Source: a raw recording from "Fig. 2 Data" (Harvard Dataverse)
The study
A project on the maturation time of fluorescent proteins in living cells. In this experiment (2014-02-16), three bacterial strains (E. coli, inferred) share an agarose microfluidic chip: mut1 and mut2 (inferred GFPmut1 and GFPmut2) and MG (inferred MG1655 parent without GFP). The 20 movies are tracks the authors cropped from five fields.

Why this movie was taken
It shows strain MG, inferred to be the autofluorescence control, in track 3 of field 2. The track is 100 µm long and 1.2 µm deep, with flow gutters at the ends (layout inferred). The medium is M9-based and the logged temperature 34.5 (°C inferred). Top panel: phase contrast, cells dark. Bottom: the same place and time in the GFP channel, brighter meaning more signal, including autofluorescence. 125 frames, one every 3 min (minutes inferred), 0 to 372 min; 0.099 µm per pixel after enlargement; no printed clock. No stimulus or medium switch is recorded. Fluorescence was smoothed and background-subtracted frame by frame, so uneven glow can remain; contrast is fixed and shared by all movies; bleaching is not corrected. Loose cells outside the track may be another strain.

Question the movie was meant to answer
What do these cells do over time in the track, and what GFP-channel signal do they give without a GFP?

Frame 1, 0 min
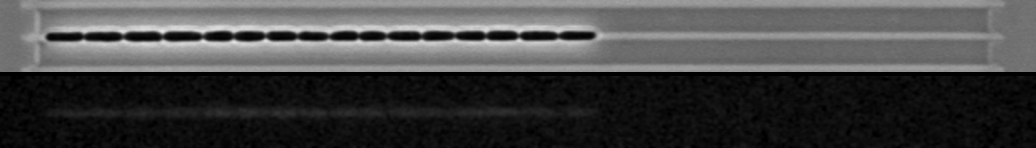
The cells are rod-shaped bacteria, inferred to be *E. coli* MG1655 without a GFP gene, confined by agarose to a narrow track where they can lie only end to end. Nutrients diffuse through the gel and along the gutters. Known *E. coli* physiology predicts that each rod will elongate by inserting new wall along its sides, then divide at mid-cell through an FtsZ-guided septum. Because daughters stay in line, growth anywhere in the row must push its neighbours toward open space, and eventually into the gutters. The experiment asks how this lineage grows and how much GFP-channel light unmodified cells emit, the baseline to separate from real GFP in mut1 and mut2.

At the start, about 16 cells form an unbroken, single-file chain about 52 µm long that reaches nearly to one track end and leaves the rest empty. The cells are evenly dark in phase, with rounded poles and smooth sides, so they look intact; lengths of roughly 2.5–3.6 µm suggest a population at mixed points in the cell cycle, though one frame cannot show growth. The GFP-channel signal is faint but follows the row and stops where the cells stop, so it comes from them, probably from oxidised flavins such as FAD and FMN.

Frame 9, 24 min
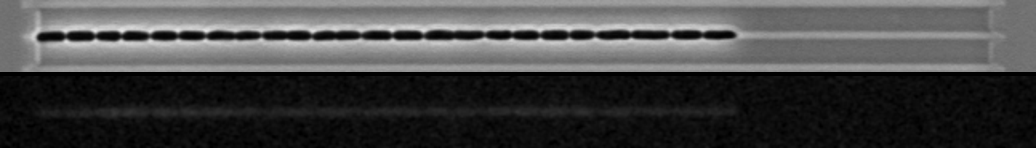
The chain is in active growth, and its lineage has gone through a wave of division. The cell leading into the empty track was about 3.5 µm long at the start; it pinched at its middle by 12–15 min and split by 21 min, and its two daughters now total about 6.2 µm. That implies length doubling in about 29 min, probably supported by supplements in the M9. Few septa closed in the first 12 min, but many did afterward, leaving shorter daughters, so the starting cells were probably less mixed in age than I suggested.

Because each cell adds length, the row pushes both ways. Its leading tip advanced about 14 µm, while at the other end cells were pushed past the track mouth and disappeared, probably washed away in the gutter. The roughly 67 µm row therefore understates total growth.

The GFP-channel glow stays faint and extends with the cells, suggesting that autofluorescent molecules are made roughly in step with growth. A slightly brighter stretch is carried toward the mouth with its cells, so that unevenness belongs to the cells rather than to the background.

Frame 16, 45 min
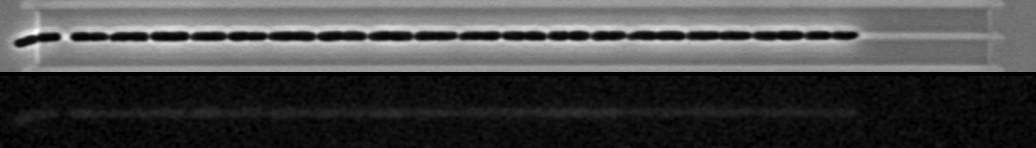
The cells spend this interval mostly elongating, and the next round of division is now beginning. The four cells nearest the empty track together lengthen about 1.6-fold in 21 min, implying a doubling time near 30 min and supporting the earlier estimate. Many cells reach about 4–5 µm. The two leaders, at roughly 5 µm, pinch more clearly at mid-cell by 42–45 min, presumably as the FtsZ-guided machinery builds septa, but they have not clearly separated.

The row lengthens only from about 67 to 75 µm, far less than this growth predicts, so roughly a third of the 24-min chain's lineage must have left by the gutter mouth. The tip gains about 12 µm, at nearly the same 0.57 µm/min as before. It does not speed up because the stretch driving it has not lengthened: the cells that stay still now lie about 10 µm closer to the tip's side of the chain, so more growth is directed backward. A longer leading section being harder to push is a possible reason. At 42–45 min, a bent, detached cell or pair straddles that mouth, either expelled kin or gutter visitors. Its signal is as faint as the row's, giving no evidence of GFP.

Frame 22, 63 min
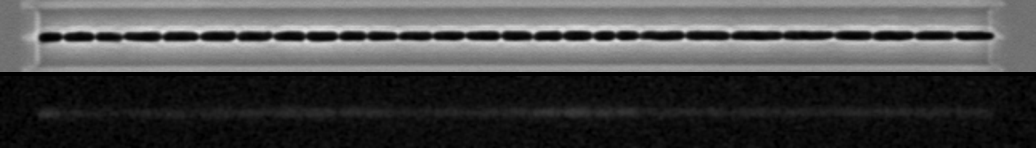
The chain has grown until it fills the track, and from here further growth must expel cells at both ends. The two leaders completed division between 45 and 51 min, about one doubling after the previous split. Their four daughters, intact and smooth, then lengthened about 1.3-fold in 12 min, again a doubling time near 30 min.

Two short cells about 36 µm behind the tip barely move. Cells ahead of them are carried toward the far end, and those behind toward the mouth, because each moves by the summed growth between it and this balance point. The tip gains speed as that stretch lengthens, reaching about 0.7 µm/min. The two short cells themselves grow more slowly, doubling in about 46 min. A cell or pair apparently slides off the row's rear by 57 min and is gone by 60 min, favouring expelled kin over gutter visitors.

Autofluorescence stays faint but is nearly twice as strong over the stationary cells as over the fast leading arm, and it drops sharply at a cell junction. Another brighter stretch, in the rear arm, is carried toward the mouth with its cells. Both point to differences between cells rather than uneven background.

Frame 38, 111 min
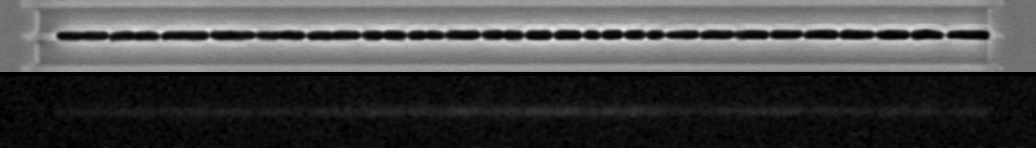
The lineage has settled into a moving steady state, with growth refilling the track while its ends shed cells. The row stays about 90 µm long with roughly 27–30 cells, although a 30-min doubling would nearly triple it in 48 min, so roughly two-thirds of that growth left. At 102 min, end cells straddle both mouths, separated from the row. At 108 min the last two far-end cells have slid outward together, opening a gap of about 3 µm that growth cannot make, so gutter flow probably pulls on them; they are gone by 111 min.

Growth is not uniform, however. The two short cells at the balance point become four but together lengthen only about 1.8-fold, a doubling near 58 min. Their immediate neighbour toward the far end becomes four cells totalling 13 µm, doubling in about 29 min. Nutrient shortage is therefore unlikely; inherited damage or stronger axial compression are guesses. Slow-growing *E. coli* are typically smaller, which fits these cells' short divisions.

The stronger glow ends at this slow family's boundary and shifts with it. The family is about 1.6 times as bright as the fast far arm while growing at nearly half its rate, as expected if flavins are diluted less by growth.

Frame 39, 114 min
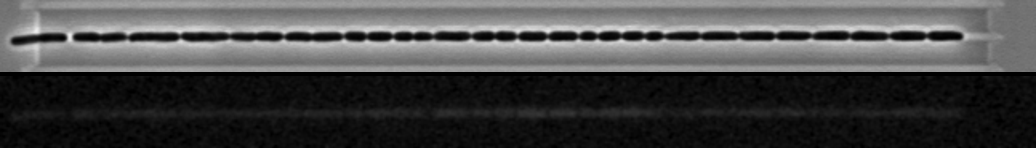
The row is caught in the act of shedding cells, and growth and removal prove to be different processes. Pushing is smooth: cells move outward in proportion to their distance from the nearly still slow family, reaching about 3.4 µm toward the near mouth in 3 min. That gradient implies doubling in roughly 29 min on this side and 31–32 min on the other, so both fast arms still grow.

Release comes in steps. The near end cell, about 5 µm long and kinked near its middle as it crosses the mouth, moves about 4.5 µm, opening a 0.7 µm gap from its neighbour. Growth from behind cannot open that gap, so gutter flow probably pulled it; the kink may lie at a forming septum. At the far end, the inner cells advance but the roughly 4 µm terminal cell is gone, presumably swept away.

The departing cell stays as faint as its kin, consistent with the row's autofluorescence rather than GFP.

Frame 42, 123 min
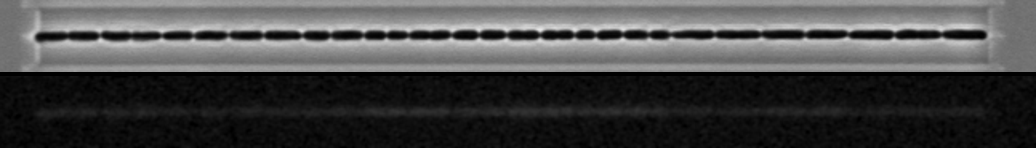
The row keeps refilling itself while its mouths clip off whatever growth pushes past them. At the near mouth the kinked cell is gone by 117 min, then the next cell by 120 and another by 123. At the far mouth the terminal cell protrudes and bends at 120 min and is gone by 123, consistent with gutter flow pulling on it.

Division and growth are out of step along the row. Three near-side cells finish septation, giving daughters of about 2–3 µm, while the far arm's seven remaining cells reach 4.0–4.5 µm without clearly dividing, suggesting they share a cell-cycle phase.

Growth differs by family rather than falling off smoothly. Doubling takes roughly 30–35 min in the outer cells but 50–60 min in the slow family, and the change comes across a single cell junction on the far side. A short pair in the near arm also needs about 60 min, although some cells between it and the slow family need only 31–40. Such patchiness fits a simple nutrient or compression gradient poorly, so inherited differences are the better guess. The faint glow is stronger over both slow groups than over fast cells, fitting reduced flavin dilution.

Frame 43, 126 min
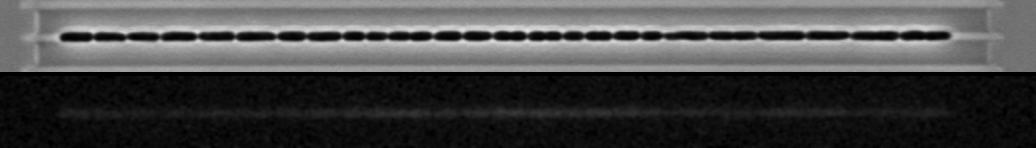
The row loses cells faster than growth replaces them, retreating inside both mouths. Two near-end cells and one of about 4 µm at the far end vanish, leaving roughly 2.3 and 3.8 µm of empty track and shortening the row from 91 to 85 µm. Growth alone would have left the far cell mostly inside, so I was wrong that the mouths clip only protruding growth. Gutter flow probably drew whole cells out.

The survivors still lengthen about 6%, doubling in about 29 min near-side, 35 min far-side and 48 min around the slow family, so the same cells still lag. The slow family slides about 1 µm toward the near mouth, moving the balance point into the far arm. Losing more cells there may have reduced resistance, though flow could also have pulled the row.

The new far-end cell, about 4.8 µm, now pinches at its middle, starting that arm's delayed septation. Faint autofluorescence retreats with the cells.

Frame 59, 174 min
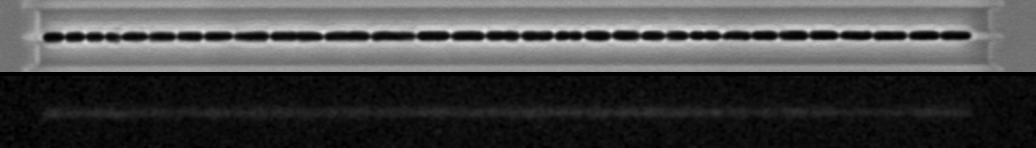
The lineage keeps its steady state, but growth rate now looks tied to family more than to position. The row stays roughly 85–91 µm long while its ends repeatedly advance and shed cells. The far arm divides almost in step around 135–141 min. Its daughters reach about 4–5 µm and divide again between 165 and 174 min, matching its doubling time of about 32 min.

The original slow family holds near the balance point, doubling in about 65 min; the lineages at its two edges are slowest, needing about 100–110 min. The near arm's short pair remains slow as it is carried: two cells totalling about 6 µm at 150 min become four totalling 7.6 at 171, doubling in roughly 65 min, while neighbours need about 30–33. It is now at the near mouth, so local crowding or nutrient depletion cannot easily explain it, and inherited differences fit better.

The faint glow is about 1.4–1.5 times stronger over both slow families than over fast cells, and the second patch travels with its family to the mouth. Reduced flavin dilution fits, though in other work stressed *E. coli* also raised flavin autofluorescence (PMC6092379).

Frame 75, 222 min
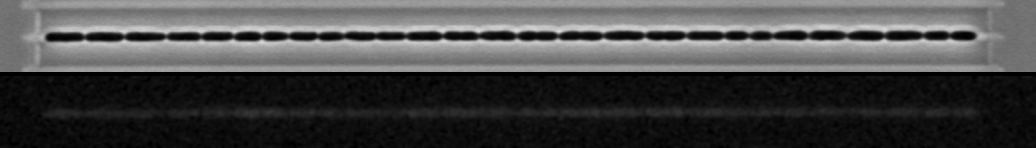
The lineage keeps refilling the track, and slow growth turns out to travel with particular cells, though not with all their kin. By 183 min the second slow family has been lost through the near mouth. The balance point has moved into the near arm, about 33 µm from that mouth, so the original slow family is carried toward the far mouth. The pair from its near edge moves about 17 µm and lengthens only about 1.7-fold in 48 min (doubling near 65 min). The pair from its far edge is slower still, gaining roughly a fifth in 33 min before it is lost. Their kin between these pairs speed up, from a doubling near 52 min to about 38. Cells now at the balance point need about 40–45 min, so position has at most a modest effect. Inherited differences that can also be lost are a guess; old-pole lineages double more slowly in other *E. coli* work (PMC6792439).

Release stays stepwise: two near-end cells vanish between 207 and 213 min, leaving 3 µm of track that growth partly refills by 222.

Autofluorescence stays faint and follows the row, but is not clearly stronger over the surviving slow pair. A brighter stretch beyond the balance point includes cells growing nearly as fast as dimmer ones, so reduced dilution is not the whole explanation.

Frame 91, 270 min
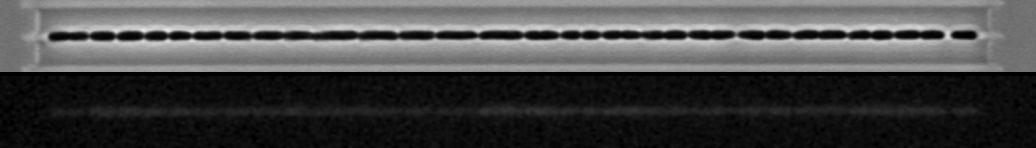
The lineage holds its steady state, with the row near 89 µm although most of it nearly doubles every 37–40 min, so more than half its growth left. That is slower than the roughly 30 min of the fast arms early on; the cause is unclear. The last short pair of the original slow family is carried to the far mouth, gaining about a third by 246 min (doubling near 52 min), and is lost by 255. A new lagging group appears in the near arm: two cells double in only about 53 min as they are carried some 13 µm toward the mouth. They glow about 1.4 times more strongly than faster neighbours and keep that glow as they move, again consistent with reduced flavin dilution.

At 243 min two far-end cells have moved out end to end, opening a gap of about 1 µm behind them. At 258–261 min a tilted cell lies across the near mouth, matching the last end cell in order and expected length (about 3 µm), so it is probably expelled kin; its signal is as faint as the row's. By 270 it is gone. At the far end, a 2.4 µm cell now sits about 0.7 µm from its neighbour while still inside the track, supporting withdrawal by flow, though drift is possible.

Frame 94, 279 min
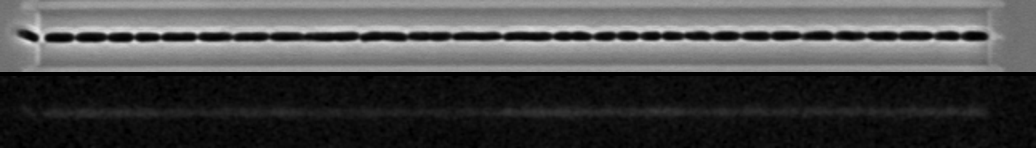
The row stays near 90 µm by shedding growth, and this interval suggests how flow can remove cells still inside the track: a protruding cell may tow its neighbour. The separated far-end cell is gone by 273 min. At 276 min the next two far-end cells move out together, the leader tilted outside the mouth and its follower still within the track but touching it. A gap of about 0.9 µm opens behind both, which growth cannot explain; it argues for flow pulling rather than drift. They may be sisters not fully separated, or merely adhering. Both are gone by 279. At the near mouth, the end cell bends out at 276 and is lost; the short cell now tilted across the mouth is probably the next in order.

Both arms lengthen about 17% in 9 min around a nearly fixed balance point, doubling in about 39 min, so release leaves growth unchanged. Departing cells carry only the row's faint autofluorescence.

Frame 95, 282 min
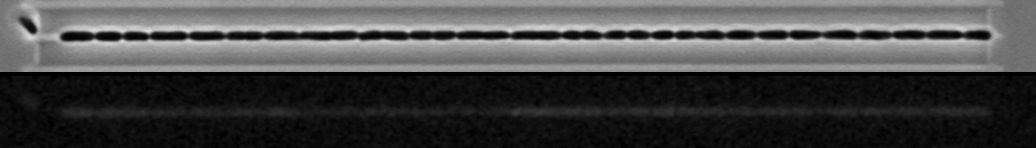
The row loses one cell from each end while the survivors keep growing, so removal and growth nearly cancel: it shortens only from about 90 to 89 µm. Cell lengths and order match best if the end cells at both mouths are gone. The remaining cells together lengthen about 5% in 3 min, again doubling in roughly 40 min, and move outward on both sides of a nearly still region in the near arm.

At the far mouth, growth alone would have pushed the roughly 2.4 µm end cell out. At the near mouth it would have left the 2.8 µm end cell about half inside, yet 2 µm of track is now empty, so flow or a tow probably finished the job. The tilted cell outside has swung round but is still about 2.2 µm long, so it is probably the same cell, lingering at the mouth as the longer one passed; its exact identity is uncertain.

Autofluorescence stays faint. Its brighter stretch begins at a cell junction and moves about 0.8 µm with it, again pointing to the cells themselves as the source of the difference.

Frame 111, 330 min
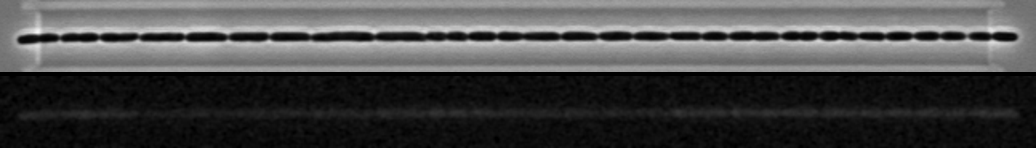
The lineage still grows steadily and sheds the excess: families near the row's middle lengthen nearly twofold in 39 min (doubling in about 41 min), so more than half of the growth left. The row's rise from 89 to 95 µm mostly reflects end cells protruding from both mouths at once. Other end cells bent or tilted across the mouths before disappearing.

A pair of sisters at the balance point, separating by about 282 min, now part ways. Both grow normally to about 4.8 µm by 315 min (doubling in about 35 min) and neither divides. One then nearly stops, at about 5 µm, while its sister on the near side continues to over 6 µm.

Autofluorescence shows inheritance clearly. The far-side brighter stretch stays faint, but its boundary follows a cell junction about 16 µm toward the far mouth. The dimmer middle expands roughly 2.5-fold and the brighter stretch about 2.1-fold (doubling in 35–39 and 44 min), so reduced dilution probably contributes. The brightness difference, about 1.6-fold, is larger than this growth difference, however, so heritable differences in flavin content are a further guess.

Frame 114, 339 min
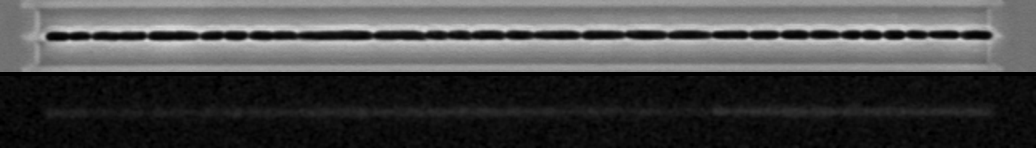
The row sheds faster than it grows, shrinking from about 95 to 90 µm, and its cells often leave in groups. By 333 min the far end loses three cells, the innermost wholly inside the track, and a 0.9 µm gap separates the next from the row. That cell then stays until growth closes the gap by 336, so steady flow alone probably does not extract inner cells; towing by protruding ones fits better. The near end loses an adjoining pair by 333 and another by 339. The far end looks unchanged at 339, but its end cell was replaced.

Growth is uneven at the balance point. The stopped 5 µm cell lengthens by only about 2% in 9 min, and its two short neighbours toward the far side by about 10% (doubling near 65 min). Its sister on the near side reaches about 7.4 µm without a clear septum, while the near arm doubles in about 35 min. The cause of the stall is unknown.

The dim far-arm stretch doubles in about 33 min, the brighter one in 45, so dilution may contribute to their difference. The stopped cell is brighter than the dim, fast cells but no brighter than the brighter stretch, so dilution is not sufficient.

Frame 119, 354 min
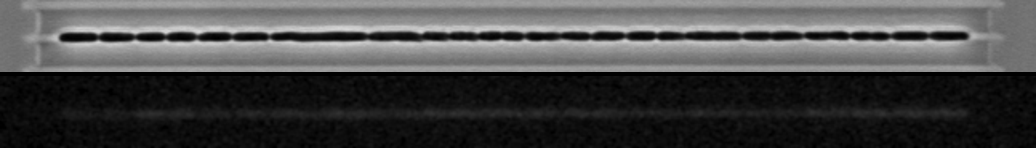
The row sheds cells a little faster than it grows, shrinking from about 90 to 87 µm, and this interval catches towing more directly. At 342 min the near end's leader crosses the mouth with its follower inside; by 345 both have moved out end to end, opening a gap of about 1 µm that growth cannot explain. By 354 a far-end pair is lost too, its inner cell previously inside, leaving about 2 µm empty at each end.

The near arm doubles in about 33 min and the far arm in 35. The balance-point cells differ: the 5 µm cell gains only about 3% in 15 min, so it remains stalled, while its two short neighbours gain about a fifth. Several 4–5 µm far-arm cells divide, but the stalled cell's sister, now a rod of about 9 µm, keeps growing (doubling in about 39 min) without a clear septum, suggesting blocked or delayed division.

The brighter stretch's edge moves about 9 µm with its cell junction. Its cells double in about 43 min, the dim ones in 32, again consistent with dilution contributing to heritable autofluorescence differences.

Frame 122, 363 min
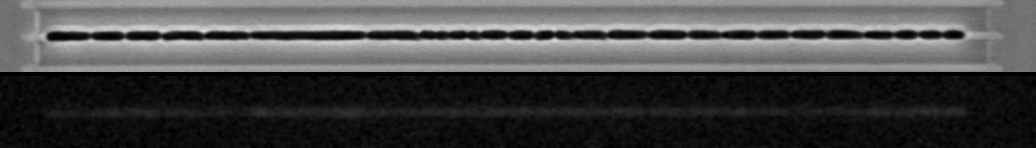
The row refills at the pace of its fast arms (both double in about 35 min), while release now removes cells one at a time. The near end loses one cell and the far end two, each after growth probably pushed it part-way through the mouth. The neighbours left behind advance only as growth predicts and no gap opens, so towing is not the only route.

Growth and division look uncoupled in opposite directions in two adjoining sisters. The long near-arm rod extends from about 9.3 to 11.2 µm, doubling in about 36 min, still without a clear septum, while its 5 µm sister shows no measurable growth. The two shorter cells beyond gain about 10% and pinch into segments near 1.3–1.8 µm, so they still divide. Such contrast across one junction, between cells born from the same division, argues against local nutrients or compression. Damage or a faulty chromosome share that blocked the rod's septation and stopped its sister is a guess.

Faint brighter patches move outward with near-arm cells. The fast rod is slightly brighter than its stalled sister, an exception to the dilution idea.

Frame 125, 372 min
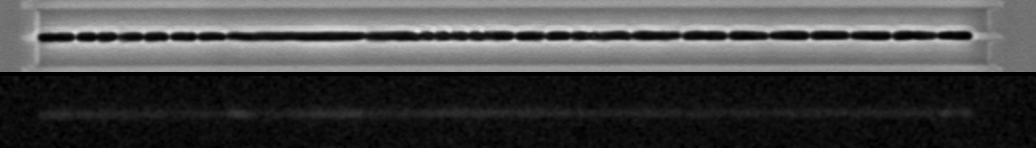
The lineage ends the movie as it has lived since about 63 min: it still grows and sheds the excess. Both arms double in about 36–38 min, yet the row only rises from about 88 to 89 µm, because one near-end and three far-end cells leave. Growth alone would have carried each at least part-way out, and no gaps open behind, so towing is again unnecessary. The near arm refills about 3.3 µm of vacated track in 6 min, while three of its cells pinch into daughters.

The long rod reaches about 13 µm without a clear septum, so wall growth continues despite delayed division; in other work *E. coli* short of FtsZ likewise fail to divide but stay metabolically active (PMC6133276). Its adjoining 5 µm sister has barely lengthened for nearly an hour, while the two short cells beyond still gain about 10%, supporting a cell-specific arrest.

Faint patches recur at both rod ends; the outer one moves about 2 µm with its pole, favouring a cellular source. Polar aggregates are a guess. Over 372 min, these cells have shown only weak autofluorescence, uneven by up to about twofold between cells, with nothing suggesting GFP: the baseline this control was meant to supply.

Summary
Growth drives this system: each *E. coli* rod elongates and divides at mid-cell, and because the gel holds daughters end to end, added length pushes the row outward. About 16 cells at 0 min doubled roughly every 30 min and filled the track by 63 min. Thereafter the row stayed near 85–95 µm. Cells moved outward on both sides of a nearly still balance point that shifted over time, and excess cells left at the mouths. Some left singly as growth pushed them out; others apparently left in groups, drawn by gutter flow or towed by protruding neighbours (108, 243, 276–279, 345 min).

Growth was not uniform. Short-celled families lagged (from about 50 to 270 min), and the main arms later slowed to doublings of about 33–41 min, for unknown reasons. By 372 min one near-arm rod had reached about 13 µm without a clear septum, beside a sister that had stopped growing at about 5 µm. GFP-channel signal stayed faint and followed the cells throughout, and it was generally stronger in slower families.

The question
The movie answers the first half clearly: these cells grow, divide and fill the track (0–63 min), then refill it while shedding the excess (111, 222, 330 and 372 min).

It answers the second half partly. The cells emit a weak signal that ends where the row ends at 0 min, extends as the row fills the track, shows no lasting decline, and differs by up to about twofold between cells; nothing resembles GFP. Flavins are the likely source, but the movie does not identify the molecule. One mut1 and one mut2 track shown at the same contrast are about four to five times brighter, so autofluorescence is roughly a fifth to a quarter of their signal: clearly distinguishable, but not negligible. This is a displayed ratio, not a calibrated level, because smoothing, background subtraction and uncorrected bleaching remain.

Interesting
1. Two sisters separating by about 282 min both grew to about 4.8 µm by 315 min without dividing. One then stopped at about 5 µm, while the other kept elongating at about its arm's rate to 13 µm (372 min). This could mean damage or faulty chromosome segregation at their birth. The contrast is fairly certain, the cause a guess. Test with *sulA* and FtsZ reporters and a nucleoid stain.

2. Slow families doubled in about 50–65 min. One kept its slow growth while carried to the near mouth; in the original family the edge lineages stayed slow while kin between them recovered (174–207 min). Partly heritable but reversible slowness, such as pole ageing, is possible; I am moderately confident of the slowness, not its origin. Test by tracking pole age across many tracks and varying nutrients.

3. Brighter stretches moved with cells and their junctions throughout, and in most intervals slower-growing cells were brighter. The same trend, weaker, appears in two other tracks of this strain and not clearly in the two GFP tracks. A cellular source is nearly certain, and reduced growth dilution of flavins probably contributes. It is not sufficient: some bright cells grew fast (192–264 min), and the arrested sister was not especially bright (339–372 min). Stress-induced flavin synthesis, reported in *E. coli* (PMC6092379), or polar aggregates could add to it. Test with raw images, emission spectra and an aggregate marker such as IbpA.

